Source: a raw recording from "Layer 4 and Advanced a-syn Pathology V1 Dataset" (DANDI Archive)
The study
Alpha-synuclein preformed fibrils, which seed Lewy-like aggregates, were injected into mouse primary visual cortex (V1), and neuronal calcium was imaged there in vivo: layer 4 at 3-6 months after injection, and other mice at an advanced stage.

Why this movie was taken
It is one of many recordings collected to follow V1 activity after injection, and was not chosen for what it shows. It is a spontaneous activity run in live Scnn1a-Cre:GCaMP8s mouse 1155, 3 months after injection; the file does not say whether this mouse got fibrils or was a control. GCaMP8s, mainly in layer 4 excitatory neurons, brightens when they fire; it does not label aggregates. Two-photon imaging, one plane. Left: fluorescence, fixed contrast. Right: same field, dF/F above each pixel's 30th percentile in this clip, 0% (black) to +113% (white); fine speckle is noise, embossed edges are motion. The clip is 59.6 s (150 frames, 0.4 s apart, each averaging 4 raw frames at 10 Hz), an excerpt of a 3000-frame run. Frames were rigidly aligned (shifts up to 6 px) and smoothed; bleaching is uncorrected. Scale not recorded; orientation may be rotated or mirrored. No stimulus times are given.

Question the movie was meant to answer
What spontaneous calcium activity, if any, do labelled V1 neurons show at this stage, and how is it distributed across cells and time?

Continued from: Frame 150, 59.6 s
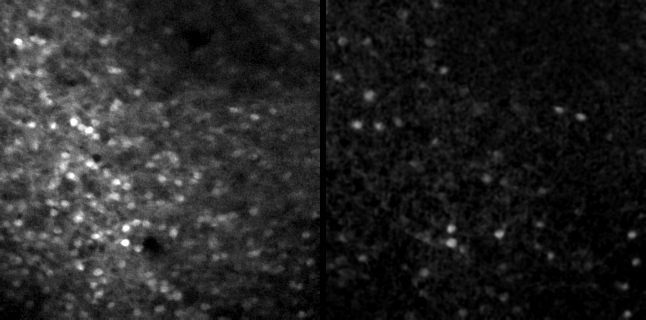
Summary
Layer 4 excitatory neurons receive thalamic and local input, restrained by inhibition. Spiking admits calcium, GCaMP8s brightens, and the signal falls as calcium is cleared. Throughout the clip a small, changing minority of neurons was active among quiet neighbours: of about 170 somata that lit up at some time, around 12 were active at once. Single cells or small groups took turns: mid-field and left cells at 12.8-13.2 s, a low diagonal row from about 15 to 24 s, a mid-field cell at 27.6 s, then a cell below the border soma to 29.2 s. Activity was weaker at 32.8-35.6 s, resumed by 36.8 s, peaked in another set at 44.4 s, and waned by 48 s. The field-wide rise at 49.6 s was mainly movement in depth. Later activity moved among small groups until 59.6 s. Several neurons fired again after quiet gaps of seconds. Signals held for seconds probably reflect repeated spikes.

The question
The movie answers this partly. Labelled V1 neurons are spontaneously active, and their activity is sparse and spatially intermingled, with turnover over fractions of a second to several seconds. The frames at 0.0, 13.2, 22.4, 44.4 and 59.6 s show the changing active sets. No convincing field-wide synchronous event appears, but cells are not fully independent: the number active rises and falls more than shuffled timing predicts, with busier and quieter spells, even when the main movement periods are left out. On average, close neighbours are no more correlated than chance.

Weak shared activity remains unsettled, because the haze often changes with movement (12.8-13.2, 49.6-51.2 s) or with overall image brightness, which also scales quiet somata (7.2-8.4, 32.4, 51.6 s). One minute cannot give reliable rates, and slow or steady firing may be absorbed into the baseline. In mice seeded with fibrils in the striatum, somatosensory layer 2/3 later showed raised and more synchronous activity (PMC8643497), but here treatment is unknown and aggregates are unlabelled, so nothing can be attributed to fibrils.

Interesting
First, two neighbouring lower-left somata burst together at 29.2 and 35.2 s, more closely matched than any time-shifted version of their traces; a left soma joined the first of these. Shared input or a recurring ensemble would fit, as could chance among many pairs. Confidence is moderate that they co-fire, low on cause. Test all 3000 frames for repeated co-activity against shuffled traces, with depth tracking.

Second, the patch around the low diagonal row was strongly co-active at 15-24 s, then at 42-46 s activity passed mainly to two neighbouring cells, one of which had fired with the row before. Shared local input with changing membership is possible, or chance among dense cells. Confidence is high that membership differs, low on mechanism. Test with per-cell segmentation and single-cell photostimulation.

Third, processes beside strongly active somata light up and fade first, while the soma stays near its peak (13.2-14.0, 27.6-28.4 s). Dendritic calcium from back-propagating spikes with faster clearance would fit; a small shift of the plane or crossing neuropil may contribute. Confidence is moderate for the first, lower for the second. Test with sparse labelling, faster imaging and a calcium-independent reference fluorophore.

